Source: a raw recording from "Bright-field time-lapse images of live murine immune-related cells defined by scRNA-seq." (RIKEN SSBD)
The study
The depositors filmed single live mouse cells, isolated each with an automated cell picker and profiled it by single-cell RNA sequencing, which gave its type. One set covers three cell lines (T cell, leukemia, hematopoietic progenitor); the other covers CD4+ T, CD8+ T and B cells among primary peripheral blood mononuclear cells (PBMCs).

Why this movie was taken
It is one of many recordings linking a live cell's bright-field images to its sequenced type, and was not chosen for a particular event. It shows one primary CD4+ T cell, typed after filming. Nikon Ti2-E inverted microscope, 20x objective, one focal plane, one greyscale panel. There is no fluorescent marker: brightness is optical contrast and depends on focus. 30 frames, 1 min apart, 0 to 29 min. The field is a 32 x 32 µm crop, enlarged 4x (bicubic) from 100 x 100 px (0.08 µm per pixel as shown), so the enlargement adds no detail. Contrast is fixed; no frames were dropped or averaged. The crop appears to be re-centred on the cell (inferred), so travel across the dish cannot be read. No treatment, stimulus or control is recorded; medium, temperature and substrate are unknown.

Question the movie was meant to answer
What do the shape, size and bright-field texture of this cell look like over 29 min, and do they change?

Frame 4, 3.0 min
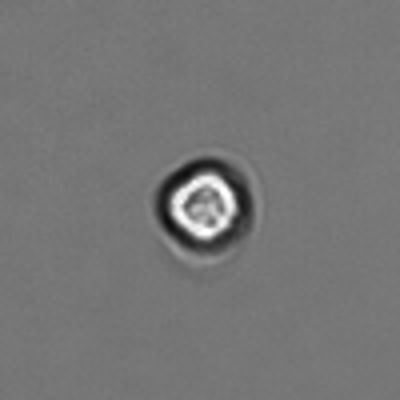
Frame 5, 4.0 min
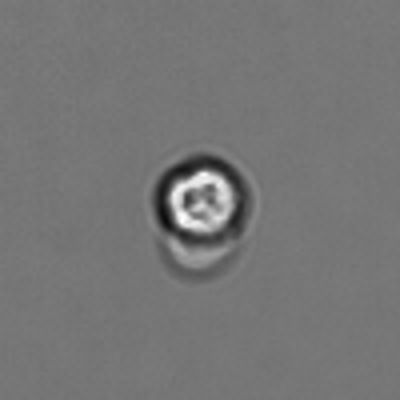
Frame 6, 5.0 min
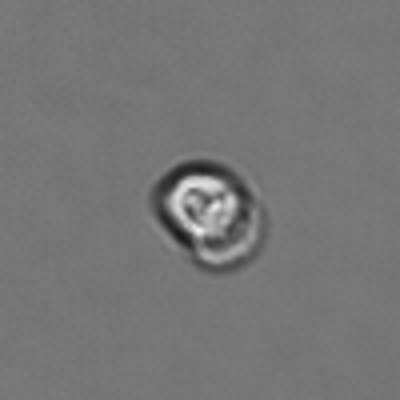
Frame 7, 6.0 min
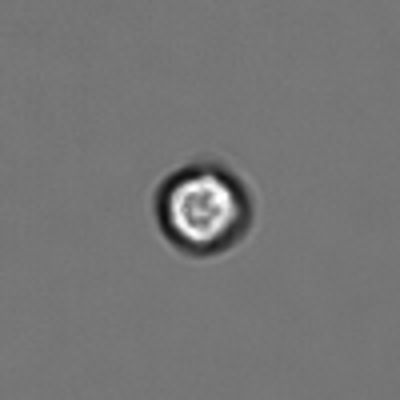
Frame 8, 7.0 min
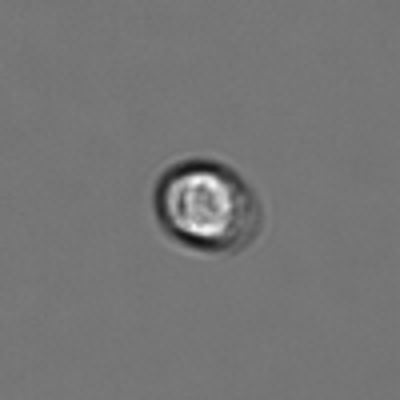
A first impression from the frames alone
The dome, caps and pale lobe appear at successive positions around the cell, as if one structure were orbiting. Seen in frames: the dome at 3 to 4 min, the cap at 5 min, the second cap at 7 min and the pale lobe at 11 and 12 min lie at angles that advance in one sense, by a little over half a turn in all, with compact views between them. The notes link only neighbouring steps (4 to 5 min, 10 to 12 min). Inference: the protrusions may be views of one elongated cell, attached or resting at one end and leaning in different directions, rather than independent blebs. That would explain why they look pale (out of the focal plane), why the body keeps nearly its full size, and why they vanish within a minute when the cell stands upright. A circulating bleb is the alternative. The blunt bulge at 2 min does not fit the order, and the position between 7 and 11 min is not followed clearly.

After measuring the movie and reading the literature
A T cell's bulges do not visibly orbit it
A blood T cell briefly put out large pale lobes at several places around itself; the lobes are real and one is as wide as the cell body, but in seven measured frames their positions do not follow one continuous orbit, and one-minute, single-plane images cannot tell a tilted cell from flat bulges or a second cell.

The tests that would show a tilting cell could not be run: there is no z-stack, no uncropped movie and no faster sampling. The ordering test, which could be run, came out against an orbit.

This mouse CD4 T cell is compact in most frames, but in 7 of 30, between 3 and 12 min, it extends large protrusions. They are real: the footprint rises from mostly 55-63 um2 to 84 um2 over a flat background.

The first reader saw them march round the cell. With 10 min left out, the angles do advance by 230 degrees in 5 of 5 steps, but shuffling those six angles gives one sense 12% of the time. With 10 min included, when the larger extension lies opposite the next lobe, only 4 of 6 steps agree (p = 0.74). Smaller bulges at 2 and 6 min break the order; a weak one at 8 min fits it. Short persistence is seen, from 3 to 7 and 11 to 12 min; an orbit is not.

Protrusions repeat in 3 of 5 other movies, two CD4 cells and one B cell; two quiet cells lack them. None of the 3 shows a directed advance. By long axis, the B cell is nominally ordered (+14/-6, p = 0.05 among four tests), which I count as unresolved evidence against a wholly random order.

The other half of the idea, a cell partly out of the focal plane, is possible but unproven. At 11-12 min the pale lobe is as wide as the body. Apparent volume exceeds 1.2 times compact in 6 of 7 protruding frames, reaching 1.66, and tracks length (r = 0.95), against 0.10 and 0.32 in the two active CD4 cells (0.43 and 0.38 without edge erosion). But that excess is not specific: one of those CD4 cells reached 1.47 and the B cell 1.71. A flat lobe would do the same, and projection in one plane could produce both the pale look and the excess. One CD4 cell shows an end of reversed contrast in a single frame, so parts of one cell may sit at different heights.

I favour one shape-changing cell partly elongated along the optical axis (45%) over thin independent lobes (35%), a stacked second cell (15%) and a true orbit (5%). This applies to this cell only; posture, attachment and mechanism are inferred.

The record does not describe the event, and its paper was not found. The nearest paper opened, PMC10562802, reports transient polarisation, weak adhesion and swimming of human naive T cells. What remains is one unexplained pale lobe in one cell, a further case of known lymphocyte shape change.

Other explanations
(1) Separate flat lamellae or blebs in the plane, pale because thin: about 35%. For: smooth narrow caps at 4-5 min, body diameter unchanged, knobs in no fixed order in other cells, volume excess also in clearly single cells (4_14). Against: the 11 min lobe is body-wide with its own texture and rim.
(2) A second lymphocyte stacked on or under this one: about 15%. For: at 11-12 min, two discs of near-equal width at apparently different focus. Against: no neighbour in the 32 um crop at 13 min or later; near-perfect stacking needed in most frames; the caps are not disc-like. Not excluded.
(3) One structure truly orbiting (circus-type bleb or precessing tilted cell): about 5%. For: three forward steps from 3 to 7 min (+14, +50, +24) and one from 11 to 12 min (+21). Against: 4 of 6 steps overall (p = 0.74), opposite-side extension at 10 min. One-minute sampling could also alias a fast rotation.
(4) Crop, focus or splice artefact creating the lobes: below 2%. One-sided structured rims on a flat background are not made by refocusing or shifting the crop. But projection in one plane can create the pale look and the apparent volume, defocus can inflate widths (Gaussian blur changed the footprint by up to 9% and rim diameter by up to 0.4 um; not a true defocus model), and selecting 6 of the 7 protruding frames creates the orbit.

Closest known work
Nearest: PMC10562802 (opened, passages): human naive T lymphocytes imaged in bright field polarise transiently in serum, adhere weakly and intermittently, and can swim without adhesion. Same: minute-scale shape change in primary T cells. Differs: human, stimulated; no pale body-wide lobe or angular order in the passages read. What is left as new: only the unexplained pale lobe at 11-12 min in one mouse cell.
PMC2808253 (opened, passages): CCRF-CEM T cells bleb and turn often when microtubules are disrupted; drug, cell line.
PMC7028084 (opened, passages): balloon-like transient protrusions in Arp3-knockdown T cells; leading-edge blebs.
PMC3212573 (opened, passages): tail-attached and swimming amoebae with side bumps travelling rearward at about 13 um/min; Dictyostelium, front-to-rear rather than orbiting.
PMC7010256 (opened, passages): spontaneously polarised CLL cells; population result.
No paper on a bleb circling a lymphocyte was found; the search covers titles and abstracts only.

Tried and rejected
First body-centroid segmentation was unstable because the bright core fragmented; replaced by the largest inscribed disc. Integrated intensity as mass was not used: contrast depends on focus. Crop position cannot reveal a fixed attachment point, since the crop is re-centred. Which lobe is higher in z could not be assigned; the sign of defocus is unknown. Apparent volume as a test for tilt was downgraded: clearly single cells exceed 1.2 too. The last two searches were not run (quota).

